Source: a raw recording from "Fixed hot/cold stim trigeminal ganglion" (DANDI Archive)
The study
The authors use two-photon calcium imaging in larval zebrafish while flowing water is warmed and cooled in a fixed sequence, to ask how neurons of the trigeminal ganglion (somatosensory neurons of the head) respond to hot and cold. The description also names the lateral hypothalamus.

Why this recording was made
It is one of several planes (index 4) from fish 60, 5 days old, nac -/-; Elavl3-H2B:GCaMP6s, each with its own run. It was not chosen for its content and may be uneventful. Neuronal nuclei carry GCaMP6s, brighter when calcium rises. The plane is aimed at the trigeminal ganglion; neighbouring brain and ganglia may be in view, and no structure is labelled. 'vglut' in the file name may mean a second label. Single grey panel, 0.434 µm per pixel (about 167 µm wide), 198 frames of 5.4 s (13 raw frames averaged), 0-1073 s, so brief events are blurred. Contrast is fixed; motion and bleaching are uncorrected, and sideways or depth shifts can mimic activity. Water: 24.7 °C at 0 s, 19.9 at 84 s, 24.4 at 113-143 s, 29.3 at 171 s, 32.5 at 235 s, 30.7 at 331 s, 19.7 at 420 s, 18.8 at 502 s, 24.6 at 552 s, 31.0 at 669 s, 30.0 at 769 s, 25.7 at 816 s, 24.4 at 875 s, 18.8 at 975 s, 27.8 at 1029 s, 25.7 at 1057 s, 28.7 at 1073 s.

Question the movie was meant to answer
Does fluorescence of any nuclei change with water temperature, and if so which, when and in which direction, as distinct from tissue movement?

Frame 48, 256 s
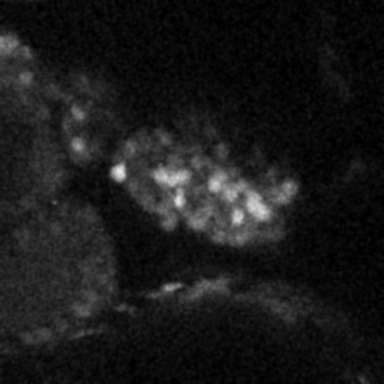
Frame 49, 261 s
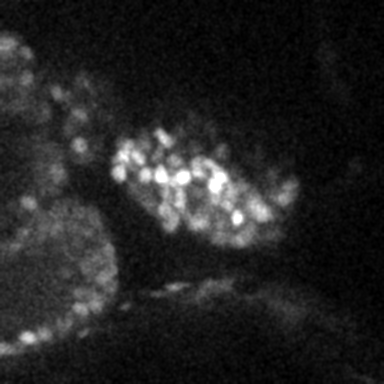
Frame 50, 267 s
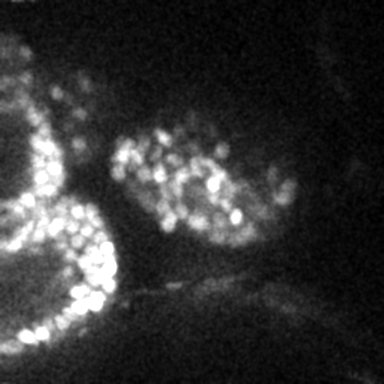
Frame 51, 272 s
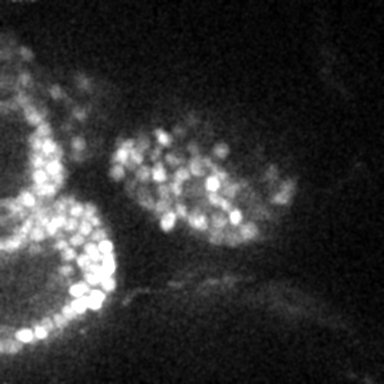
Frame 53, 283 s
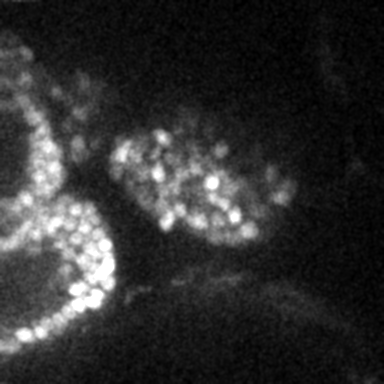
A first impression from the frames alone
Single mass discharge that appears in the ganglion about one frame before the brain. More than half of the resolvable ganglion nuclei brighten at 256 s while the lobe and wall are still faint. The brain begins to rise at 261 s and is near-uniformly very bright at 267 s. The movie shows the order; the cause is inference. Sensory drive could have ignited a seizure-like or arousal discharge, or one struggle could have engaged both. It happened once, after the 32.5 °C peak, and not in the milder second heating.

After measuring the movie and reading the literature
Ganglion flashes seconds before one brain-wide discharge
In one recording of one warmed zebrafish larva, some head sensory neurons lit up several seconds before every measured brain neuron in view flared for about a minute and then dimmed below normal; it happened once in six recordings, and whether the first flash caused the flare is untested.

What would settle the cause is missing: raw-rate onsets, tail movement, field potentials, simultaneous planes and ablation were not available. What follows is one event in one of six recordings.

While water was held near 31.5 °C, all 51 segmented nuclei of the brain lobe and wall in one plane brightened about 8.5-fold within one or two 5.4 s frames. They stayed bright for roughly a minute, faded, and left the brain 20-25% dimmer for minutes. Most ganglion nuclei took part.

The ganglion did come first. In frame 48 it had completed 21% of its rise; lobe and wall had completed 0.2%, inside their noise. Between 15 and 25 of 50 ganglion nuclei were up, depending on the test, so 'more than half' is too strong. A model of the averaging puts about four transient nuclei 6-9 s ahead of the brain, with many others not clearly ahead. Averaging could not produce this order, because brain light is absent from frame 48, but it blurs the lead and would hide seizure oscillations. Clipping understates brain amplitude. Tissue shift and lamp change do not explain it.

Did the ganglion ignite the brain? Evidence against: in five other movies, 45 ganglion rises, 16 as large as this one, were followed by no discharge; the lobe rose at most 11.5%. A fold near the eye moved most in frame 48, so a struggle, perhaps driven by a discharge beginning out of plane, could have excited sensory cells. Evidence against that ordinary reading: this movie has no other ganglion burst, three of the four early transient nuclei never fire so strongly again, recruitment at frame 49 far exceeds ordinary bursts, and the fold moved nearly as much at frames 2 and 37 without a burst. The ganglion may also have been the first tissue overtaken by one pathological state. I put ignition at about 13-15%, a by-product burst at about 60%, first-recruited tissue at about 25%.

Heat is not sufficient: five other runs reached 32.1-33.5 °C without an event, and this larva's second heating to 31.3 °C produced none. One event cannot show that heat contributed. Seizure and spreading depolarisation cannot be separated here; my onset and offset speed estimates disagree.

The nearest opened paper, PMC11790490, shows brain-wide calcium waves after electrical stunning and cites similar waves in heat-induced dysfunction; that heat paper could not be opened. Drug-induced generalised discharges are well documented. The possible novelty is narrow: the relative timing of trigeminal ganglion and brain in one event. The dataset record does not mention it.

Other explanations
1) Sensory drive ignited the brain (about 15%). For: earliest ganglion cells lead by 6-9 s (modelled); this movie's only ganglion burst preceded its only discharge (1 of 1). Against: 0 of 45 rises elsewhere did so; the lag far exceeds synaptic delay, though a slow build-up is possible.
2) The ganglion was simply the first tissue recruited by one pathological state (ionic, hypoxic or thermal), with no synaptic drive either way (about 25%). For: 47/50 ganglion nuclei are up by frame 49, most stay up with the brain, half-off is nearly shared. Against: the transient early nuclei; ganglion shows no lasting undershoot (0.97).
3) By-product burst, out-of-plane discharge or independent (about 60%, above).
4) Type of brain event: spreading depolarisation about 45%, seizure about 55%. For the first: single rise, 51/51 recruited, plateau, undershoot; lobe-to-wall lag gives very roughly 50-90 µm/s. Against: the offset gradient gives about 8 µm/s, there is no gradient within the wall, and oscillation would be hidden by averaging.
5) Heat sufficient (about 10%). Against: 0 of 5 other runs at 32.1-33.5 °C; none at this larva's second heating to 31.3 °C. Decay after cooling starts at 313 s is one coincidence.
6) Ordinary arousal or struggle (about 10%).
7) Artefact (<3%): no duplicated frames, background change 10.8 to 13.8, shifts <=0.5 px, onset differs between tissues.

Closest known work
Nearest opened: PMC11790490 (passages). Electrically stunned larvae show brain-wide calcium waves; it notes waves akin to spreading depolarisation in heat-induced neural dysfunction, citing Andreassen 2022. Same: generalised calcium wave. Differs: shock, larvae die, no ganglion in the passages read.
PMC9522358 (Andreassen 2022): tried, not in the open collection. Probably closer, judged by that citation and title only.
PMC5583756 (passages): calcium wave after cardiac arrest. Differs: cause, neuronal death.
PMC6424556 (passages): recurrent PTZ ictal-like events, anterior to posterior. Differs: drug, paralysed, no trigeminal ganglion in the passages read.
PMC6707163 (passages): abrupt transition to generalised seizure under PTZ. Differs: drug.
PMC9139036 (passages): PTZ seizures, nuclear GCaMP6s, caudo-rostral ictal wave. Differs: drug.
PMC6899022 (passages): light-triggered reflex seizures in gabrg2 mutants, lasting several seconds. Differs: mutant, light.
Left as new, within this limited search: the order of trigeminal ganglion and brain in one such event, with no convulsant listed, at about 31.5 °C.

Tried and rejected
Focus or shift artefact: rejected, shifts <=0.5 px. Illumination step: rejected. Saturation making the plateau: rejected, 14 unclipped nuclei agree. Averaging making the order: averaging cannot move brain light out of frame 48, where lobe and wall rise 0.2%; it does limit the size of the lead. Slow indicator: brain rise is abrupt with the same sensor, though expression may differ. My own first reading, that frame 48 was an ordinary movement burst, is weakened: this movie has no other such burst, and fold motion is an inconsistent marker. Wave inside the brain: onset gradient in the lobe only (rho 0.45, p 0.005), none in the wall; onset and offset speeds disagree, not claimed.

